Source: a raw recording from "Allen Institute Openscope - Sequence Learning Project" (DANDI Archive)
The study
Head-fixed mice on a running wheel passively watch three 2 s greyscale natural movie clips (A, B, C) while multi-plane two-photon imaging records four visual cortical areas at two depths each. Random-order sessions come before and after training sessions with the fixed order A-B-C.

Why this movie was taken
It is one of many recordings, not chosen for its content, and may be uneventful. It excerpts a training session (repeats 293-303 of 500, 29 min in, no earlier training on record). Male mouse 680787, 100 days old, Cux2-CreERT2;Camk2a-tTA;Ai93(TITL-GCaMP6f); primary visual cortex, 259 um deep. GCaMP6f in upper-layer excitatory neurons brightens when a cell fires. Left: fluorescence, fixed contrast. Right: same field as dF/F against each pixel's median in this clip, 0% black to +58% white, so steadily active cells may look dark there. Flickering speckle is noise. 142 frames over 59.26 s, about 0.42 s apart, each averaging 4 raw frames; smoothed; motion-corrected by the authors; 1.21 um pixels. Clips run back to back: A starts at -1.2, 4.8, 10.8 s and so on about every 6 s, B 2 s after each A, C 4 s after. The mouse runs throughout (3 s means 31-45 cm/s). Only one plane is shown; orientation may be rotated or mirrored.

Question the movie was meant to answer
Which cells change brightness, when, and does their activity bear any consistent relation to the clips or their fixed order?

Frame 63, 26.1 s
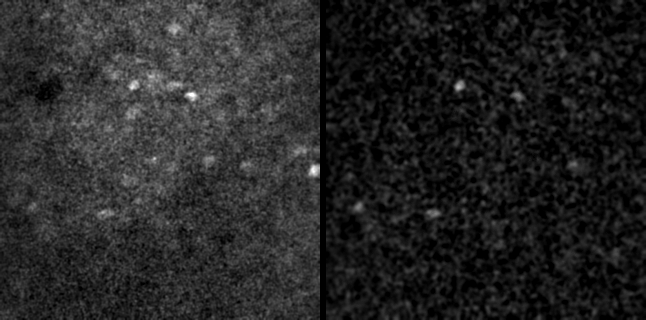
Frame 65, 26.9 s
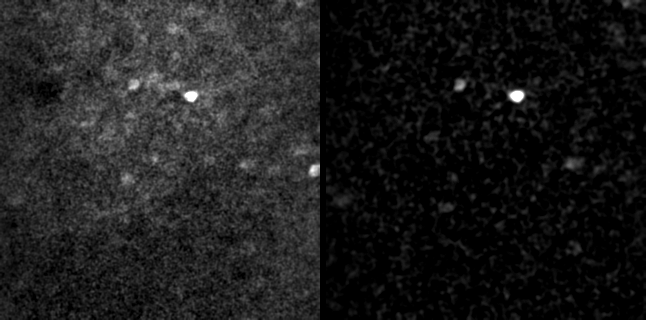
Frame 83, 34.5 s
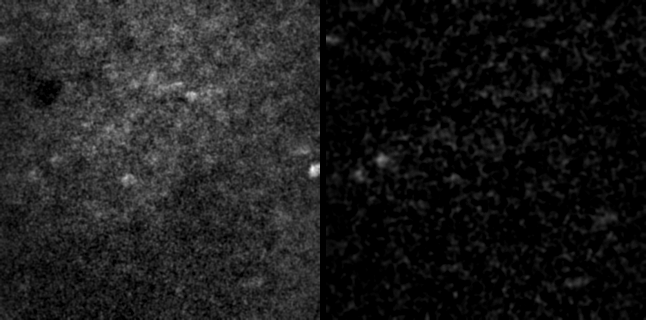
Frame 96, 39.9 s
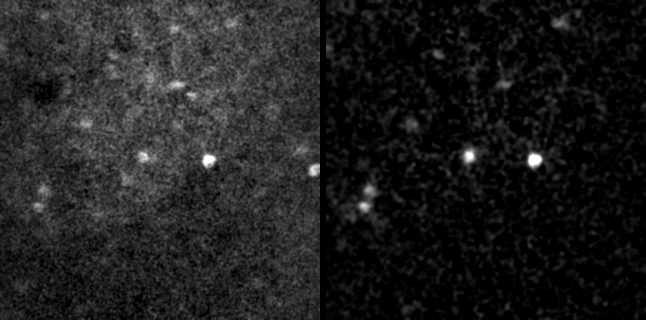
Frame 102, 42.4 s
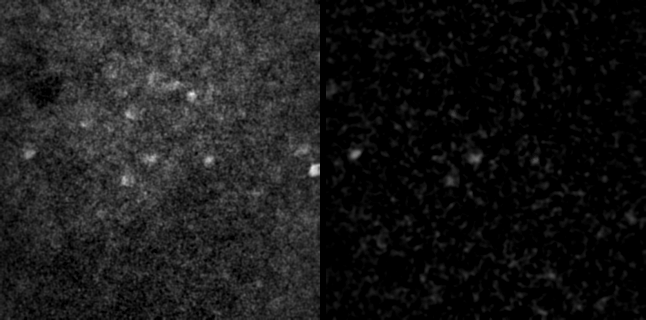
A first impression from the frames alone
The 'clip-indifferent' above-centre cell may re-burst near the end of C, but only after about 20 s. Seen: the notes call this cell unlocked, but its rebounds and new rises recur close to the C-to-A change: 22.7 s (1.9 s into C), 28.6 s (1.8), 40.8 s (already up, 2.0), 46.7 s (1.9) and 58.4-58.8 s (1.6-2.0). It also needs fresh spikes between 52.1 and 53.4 s. It failed near 34.5 s, and no comparable event is evident at 10.1 or 16.8 s. Inference: a stimulus-timed or anticipatory kick sits on top of long episodes whose duration is set internally. Late C precedes the restart of the learned loop, so end-of-C scene drive and expectation of A are confounded. The phase was picked after the fact.

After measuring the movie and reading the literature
A bursting visual neuron keeps time with movies
In one minute of recording, a mouse visual neuron that seemed to ignore the repeating film clips rose near the end of clip C in 8 of 10 loops and near the end of clip B in 5 of 10, but this was not reproduced at the same spot two and three days later, and its cause was not tested.

What speaks against a general claim comes first. The pattern rests on one cell, one minute and ten loops. The same spot did not show it clearly on later days: about 1 late-C event in 10 fixed-order loops on day 102 and none after 9 C clips in random order on day 103. The test that could separate scene from expectation, the same cell in the random block of the same session, cannot be run here.

Within this movie the observation holds. The soma trace is clean and the surround flat. Late C brings a rise in 8 of 10 loops, including an isolated one at 4.6 s and a small one at 34.5 s, so 'only after 20 s' and 'failed near 34.5 s' need correcting; 10.5 s truly fails, and the rise near 17 s comes mainly after A begins. Late B, which the reader missed, has a rise in 5 of 10 loops, late A in none.

The phase was chosen after the fact, so I used a test that chooses none: drive is locked to the true 6.01 s loop (p<0.001) and to none of eleven wrong periods. This survives clipping the bright frames and changing the decay constant. The late-C window alone survives a search over all windows when loops count equally (p=0.002-0.015), but not when weighted by amplitude (p=0.09-0.12), nor in the dimmer unsaturated rim (p=0.42), and a rigid shift of the onset train gives p=0.06-0.09. Loop locking is therefore firmer than late-C specificity.

The simplest explanation is drive by moments of the films, with an amplitude that varies, blurred by roughly 1 s calcium decay into long episodes. That scene content is the cause is inferred. My first thought, a slow gain tied to running, weakened on checking: B and C drive co-vary over ten loops (rho 0.75) but only marginally without the quiet start (p=0.09), and the running correlation vanishes after detrending (p=0.18). Expectation of A is not needed, since late B is driven too. Frames last 0.42 s and four late-C frames may straddle A onset, so part could be an onset response; two rises precede A under either timing convention.

In the later random session the spot fired mainly in A (5 of 12 A clips; p=0.02-0.03, post hoc). Drift, stillness, a 6-8 um depth shift or order could each explain that; identity across days is probable, not certain.

Nearest known is PMC8397750: movie episodes fixed in time but unstable in gain. Drift (PMC8397766) and untrained pre-sequence ramps (PMC10849505) are also known. No paper on this dataset was found. What remains is a corrected label for one cell.

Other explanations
1. Anticipation of A or of loop restart (about 10%). For: 34.5 and 58.4 s rise before A under either timing convention; absent in random order (0 of 9 C). Against: late B is driven too (5/10), so it is not special to restart; the fixed-order comparison while stationary is also nearly silent at late C (about 1/10), so the random-session absence carries little weight. The needed test (same cell, same session, C followed by B or C) cannot be run here.
2. Onset response to C and A (about 12%). For: several frames straddle onset, and drive continues 0-1 s into A at 17.2, 41.2-41.6 and 53.4 s. Against: 2 events end before onset; no B-onset response; none in the random session.
3. Internally timed episodes with chance phase (about 7%). For: rigid-shift test p=0.06-0.09, rim any-window p=0.42, one minute, phase noted after the fact. Against: per-loop shift p<0.001, no wrong period locks.
4. Artefact (about 3%). Against: flat surround, compact soma footprint, survives clipping.

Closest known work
Nearest: PMC8397750 (opened, matched passages): mouse V1 neurons answer a repeated natural movie with sparse episodes precise in time but unstable in gain across weeks, with different episodes of one neuron varying differently. Same: time-fixed episodes of unstable size. Differs: here the change is within one minute, and clips are short and looped. Left as new: only this one cell's relabelling.
PMC8397766 (opened, matched passages): V1 movie responses drift across sessions, about 2.4 events per neuron. Could account for the change by days 102-103. Differs: no A-B-C training.
PMC10849505 (opened, matched passages): L2/3 V1 sequence learning; some cells ramp before the next sequence, already at baseline and unchanged by training. Same: an end-of-loop rise that looks anticipatory. Differs: sequence elements ABCD with a grey gap.
PMC9481246 (abstract only): behavioural state contributes to apparent drift.

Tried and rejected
- Motion, neuropil, neighbour: annulus and field flat; footprint centre (95.6, 190.7), compact; the up-left neighbour lit at 40.8-41.2 s is separate.
- Processing: display saturation (up to 72% of mask pixels at peaks) cannot create rises and clipping the trace at 500 keeps the locking. Averaging 4 raw frames and 0.9 px smoothing could blur a rise by up to one frame, so it could make an onset response look late-C, but not create loop locking. The one-minute excerpt could by chance overstate the pattern. Right-panel dF/F was not used for tests.
- Running as the gain: not supported after detrending.
- Random session as a decisive test: not usable, see rivals.
- Population surge at late C in the main movie: small at most (0.093 against 0.065-0.088).
- A looser ROI set included vessel-edge spots; replaced by the stricter set. ROIs were picked automatically, not verified one by one as cells.

